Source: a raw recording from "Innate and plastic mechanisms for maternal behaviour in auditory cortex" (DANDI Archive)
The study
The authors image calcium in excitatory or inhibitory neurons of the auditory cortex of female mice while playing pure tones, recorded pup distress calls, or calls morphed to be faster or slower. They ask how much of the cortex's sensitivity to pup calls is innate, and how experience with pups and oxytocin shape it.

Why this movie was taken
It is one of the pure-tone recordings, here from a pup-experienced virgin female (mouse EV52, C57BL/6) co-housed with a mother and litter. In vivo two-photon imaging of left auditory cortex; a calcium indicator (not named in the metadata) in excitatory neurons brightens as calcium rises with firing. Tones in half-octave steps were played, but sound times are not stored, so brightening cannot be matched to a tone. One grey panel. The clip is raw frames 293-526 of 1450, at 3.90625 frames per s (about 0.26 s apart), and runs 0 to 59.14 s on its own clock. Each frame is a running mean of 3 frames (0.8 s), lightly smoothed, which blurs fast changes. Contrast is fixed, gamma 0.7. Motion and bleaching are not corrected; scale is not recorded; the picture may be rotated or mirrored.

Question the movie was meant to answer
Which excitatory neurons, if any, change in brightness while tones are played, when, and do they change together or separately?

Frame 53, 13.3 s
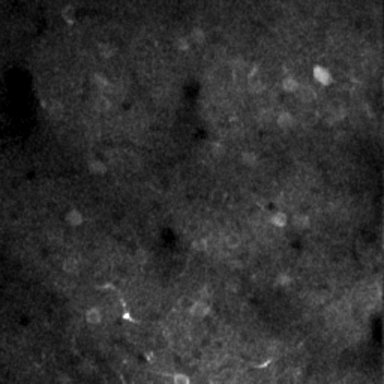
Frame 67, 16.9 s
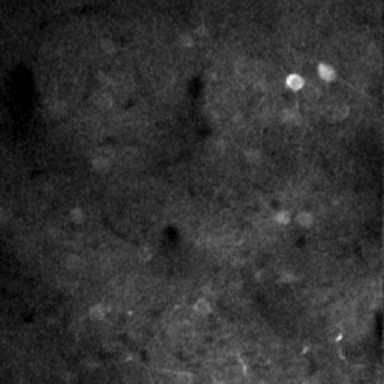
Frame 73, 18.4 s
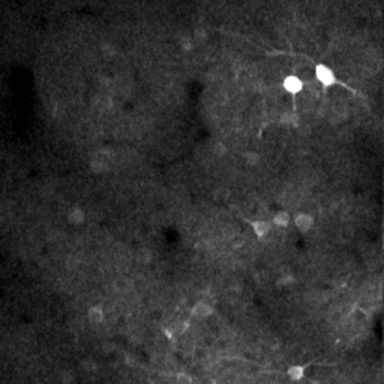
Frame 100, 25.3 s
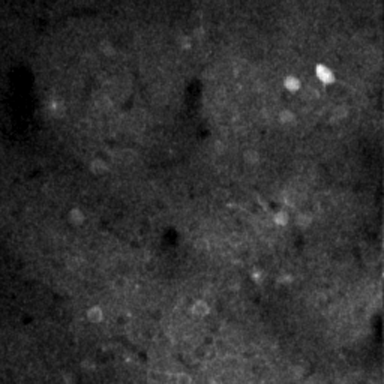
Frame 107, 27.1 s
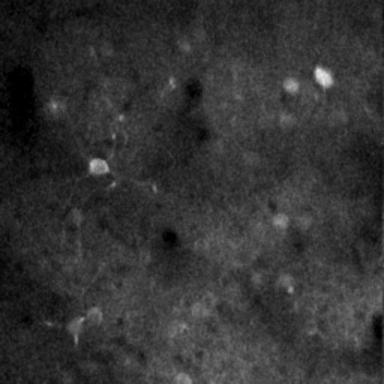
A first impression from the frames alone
The large neuropil rises seem to fall into two kinds, with different cells following each. After the rises at 12.3, 37.9 and 58.4 s the upper-edge soma appears (clear at 13.3 and 38.7-40.5, faint at 59.1 s). The site just above the lower-left ring lights as well: as the end of a branch at 13.3 s and as a soma at 38.4 and 59 s. After the rises at 27.6 and 32.8 s the tapered cell and right pair member fire instead, and the first set is not evident. A similar bulk signal therefore hides two cell sets. Inference: two tones, or a tone in two network states. The notes treat the five rises as one kind of event.

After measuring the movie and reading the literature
Similar background flashes, different neurons joining in
In mouse auditory cortex one weakly labelled cell lit in three of the five largest background brightenings and in none of the other nine sound-rhythm cycles, while two brighter cells lit in the other two (and sometimes elsewhere); whether different tones caused this cannot be tested, and the wider population does not split into two sets.

What cannot be tested comes first. No tone times are stored, so whether the two kinds of rise are two tones is open, and the wider population does not support a split: with the named cells and the bottom-edge cell's group removed, the other 78 sites show none.

What is seen is narrower. The background of fine processes brightens on a roughly 5.12 s rhythm, with five large rises of 6-12 %. A dim ring-shaped soma at the upper edge lights in 3 of 3 of the rises at 12.0, 37.6 and 58.4 s and in 0 of 9 other cycles. It has the same outline each time and stays dark in eight other motion episodes. Focus does slip at the third event, so its size there is uncertain. The soma above the lower-left ring joins clearly in 2 of 3; at 13.3 s the bright object is an overlapping neurite, with only a small soma signal beneath. A further cell joins clearly in 2 of 3.

The tapered cell and right pair member fire in 2 of 2 of the rises at 27.7 and 32.8 s. Each also fires in other, smaller-rise cycles, and the bottom-edge cell fires in both kinds. Of 90 sites, 3 favour the first kind, 5 the second, and 7 respond in some of each. The first three cycles form the most similar triple beyond shuffle in only 3 of 6 analyses, and nearby sites may belong to one neuron. Background maps do not divide by kind; the best match crosses them. Two other tone movies show nothing above shuffle. Under pup calls the upper-edge cell shows no event in one minute.

The frame averaging cannot invent a cell that appears in some cycles only, but an excerpt of 12 cycles, the last cut short, can make a split out of small numbers. I favour sparse, overlapping and unreliable tone responses on a shared input (55 %), over chance selection (25 %), network state (15 %) and motion or overlap (5 %). This is inference. It is also ordinary: co-tuned auditory cortex cells intermingle with others and repeats of one tone recruit differing ensembles (PMC12685297). The source paper could not be opened. Matching all cycles of the full recording to the tone list would decide it.

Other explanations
1. Chance coincidence of a few sparse cells, picked after looking: about 25 %. For: a check remainder is null; three responses all falling in the five biggest of 12 cycles has chance 10/220=0.045 before counting the cells looked at. Against: the lower-left soma joins the upper-edge cell, and the first-set correlation survives removing those two sites (0.21-0.22).
2. Network or arousal state: about 15 %. Order A, B, B, A, A; no behavioural record, so untested.
3. Motion, focus or neurite overlap as the main cause: about 5 %. Explains most of the 13.3 s lower-left signal; focus shift may alter the size of the 59 s signals, but dendrites are visible on the lower-left soma.
Within the best explanation, graded tuning to several tones is likelier than two discrete kinds: cycles 1 and 10 also match (0.40).

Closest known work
Nearest: PMC12685297 (opened, passages): mouse auditory cortex co-tuned and non-co-tuned cells intermingle, and repeats of one tone recruit differing small ensembles. Same: sparse local sets with missing members. Differs: known tones, many repeats, optogenetic stimulation; passages read do not compare with bulk neuropil. Left as new: only this one-minute example, with tones unknown.
PMC4697675 (opened, whole abstract): cites Bathellier 2012 for a few discrete local activity states; a model with complex sounds. Bathellier not opened.
PMC7331716 (opened, passages): neighbouring A1 cells differ in preferred frequency; neuropil is subtracted. Static tuning.
PMC7269667 (opened, passages): local heterogeneity in ferret and mouse; neuropil can change a cell's apparent best frequency. Average tuning.
PMC8387235 (opened, passages): maternal behaviour, photometry and units; does not address this.

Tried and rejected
Motion as cause of the upper-edge signal: not supported, dark in 8 other episodes. Lower-left soma as source of the bright 13.3 s object: rejected, it is a neurite.
Population split: max-triple p is 0.010 and 0.002 (90 sites, short and long window), 0.43 and 0.026 (72), 1.0 and 0.46 (49). Of the 10 ways to divide the five rises 3/2, the reader's ranks 2nd or 1st with all 90 sites, 1st without the bottom-edge group, 5th without the named cells, 7th or 1st without either. Shuffle p values for the stated first set (at most 0.007 with the bottom-edge group or the named cells kept) are not pre-specified, since the set was chosen on this movie.
Second-set pairing falls to 0.12-0.19 without the bottom-edge group (p=0.14, 0.065). The 2-6 cross pair (0.34) falls to 0.00 then. Average-linkage clusters separate the two sets at 2-5 groups but include small-rise cycles. Repeat in two tone movies: none. Part of the a check script stopped on an error; its latencies were recomputed in a check.
Processing: the 3-frame mean blurs order within 0.8 s and cannot create a cell appearing in only some cycles; it does limit latency claims. Nearby sites can share one neuron, which inflates similarity. The excerpt (12 cycles, last one cut off) could produce an apparent split by small numbers. A single plane could hide members out of focus.

